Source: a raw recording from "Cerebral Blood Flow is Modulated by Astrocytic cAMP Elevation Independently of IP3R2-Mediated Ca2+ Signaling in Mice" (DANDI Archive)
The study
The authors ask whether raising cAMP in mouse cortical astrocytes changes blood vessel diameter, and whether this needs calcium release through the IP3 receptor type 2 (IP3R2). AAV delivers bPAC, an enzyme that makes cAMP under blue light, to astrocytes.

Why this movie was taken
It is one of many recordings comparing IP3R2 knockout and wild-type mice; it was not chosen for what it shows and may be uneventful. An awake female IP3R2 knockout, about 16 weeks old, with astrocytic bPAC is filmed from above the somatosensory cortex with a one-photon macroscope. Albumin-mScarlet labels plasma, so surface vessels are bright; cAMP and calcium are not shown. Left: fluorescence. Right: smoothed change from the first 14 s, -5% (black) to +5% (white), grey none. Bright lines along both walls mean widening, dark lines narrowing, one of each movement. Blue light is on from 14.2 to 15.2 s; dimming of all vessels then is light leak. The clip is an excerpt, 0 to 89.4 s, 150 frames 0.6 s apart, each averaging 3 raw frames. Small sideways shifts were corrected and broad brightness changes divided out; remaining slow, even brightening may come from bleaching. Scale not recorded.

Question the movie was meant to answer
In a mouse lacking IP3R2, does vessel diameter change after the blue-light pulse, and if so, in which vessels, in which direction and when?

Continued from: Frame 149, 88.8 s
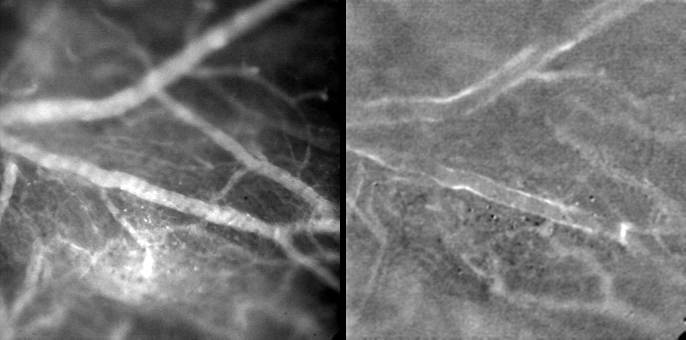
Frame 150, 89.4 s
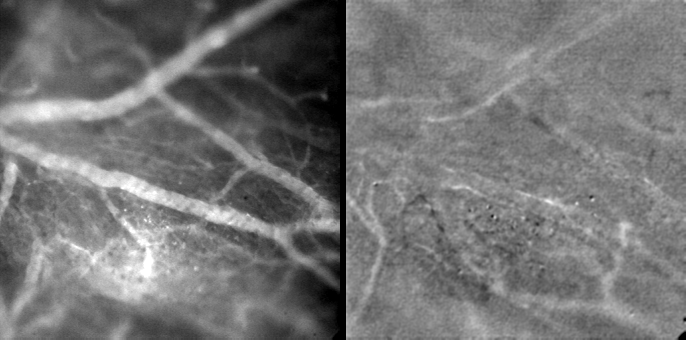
The widening is subsiding about 75 s after light onset, but the trunks have not fully returned to resting calibre. Within one 0.6 s step they go from about 6 to 7% to about 3 to 4% wider than baseline. The lower trunk keeps only broken, thin bright segments on its walls, the upper trunk has faint bright walls, and its side branch is nearly back at baseline. The steepest fall came just before, from about 14% to 6% between 88.2 and 88.8 s. Such a fast fall suits dropping pressure at least as well as smooth-muscle contraction.

The descending branch and the probably deeper vessels below the lower trunk stay bright, consistent with later filling or refocusing. The band at the lateral fork now continues into one of these vessels, which supports a joining or crossing vessel. A short dark segment near the diagonal vessel's junction probably reflects red-cell content.

The recording ends without a sustained response that could be dated to the light. The early post-light widening required no IP3R2, but its cause remains unresolved.

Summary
In this awake mouse, pial vessel calibre reflects mural-cell tone and distending pressure, and astrocytes can influence that tone. Before the light both trunks already changed calibre together every few seconds, mostly by 2 to 4%, with one 6 to 7% widening at 1.2 s. About 2 s after light onset both trunks and several branches widened by about 12 to 16% (peak 16.2 s), returning to baseline by 19.2 s. Fine branches then dimmed briefly, probably through red-cell content as much as calibre.

The trunks later narrowed together by 3 to 5% at 29.4 and 45.0 s, and nearly as much at 67.2 and 82.2 s, no deeper or only slightly deeper than the dip at 12.0 s. Without new light they widened modestly at 46.8 to 49.2 s and 75.6 to 76.2 s, by about 10% at 52.8 to 53.4 s, 5 to 6% at 61.2 to 64.2 s, and 13 to 17% at 87.6 to 88.2 s. The larger episodes came with signs of cortical movement. At 89.4 s the trunks were still 3 to 4% wide. Arousal, movement-linked pressure and vasomotion probably dominate; cAMP itself was not seen.

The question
Partly answered. Diameter did change after the pulse: both trunks, the upper side branch, the descending branch and the lateral forks widened from about 15.6 s, peaked at 16.2 s and had lost about half their gain by 17.4 s, while the diagonal vessel changed by no more than 1 to 2%. Wall sharpness and position changed too little to explain it. No sustained dilation or constriction followed. In another recording from the same mouse, large vessels also widened right after the pulse, by about 15 to 20%, and again at 33.6 s without light. A response to the pulse is therefore likely in this animal, but unlit widenings as large as 13 to 17% mean its cause is open: cAMP, a reaction to the light, or direct relaxation of arteriolar smooth muscle by blue light, known in mice without light-sensitive proteins [PMC5290324]. bPAC-driven cAMP in neurons falls by half only over about 10 s [PMC8522238], so a 3 to 4 s transient is not an obvious match. This shows that the bed can widen without IP3R2, but not whether IP3R2 normally contributes.

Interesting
First, the two trunks and their branches rise and fall together, while the diagonal vessel keeps within 1 to 2% during even the largest episodes. Arteries reach full dilation within a few seconds of movement whereas veins dilate over tens of seconds [PMC8802326], so the trunks are probably arterial and the diagonal vessel venous; confident in the difference, moderately in the identity. Flow direction and mural-cell labelling would test it.

Second, the lateral loop stays dark for long periods, turns bright by 52.8 s and later fluctuates. It may switch between red-cell-rich and plasma-rich flow, or change calibre; confidence is low because focus and position contribute. Two-photon line scans with labelled red cells could distinguish these.

Third, the larger unlit widenings accompany cortical movement and can end within a second, at 64.8 s for example. A rise in pressure may add passive distension to active relaxation; moderately confident in the association, less in the mechanism. Recording locomotion, pupil and intracranial pressure, with light-only controls lacking bPAC, would test this and help isolate any cAMP effect.

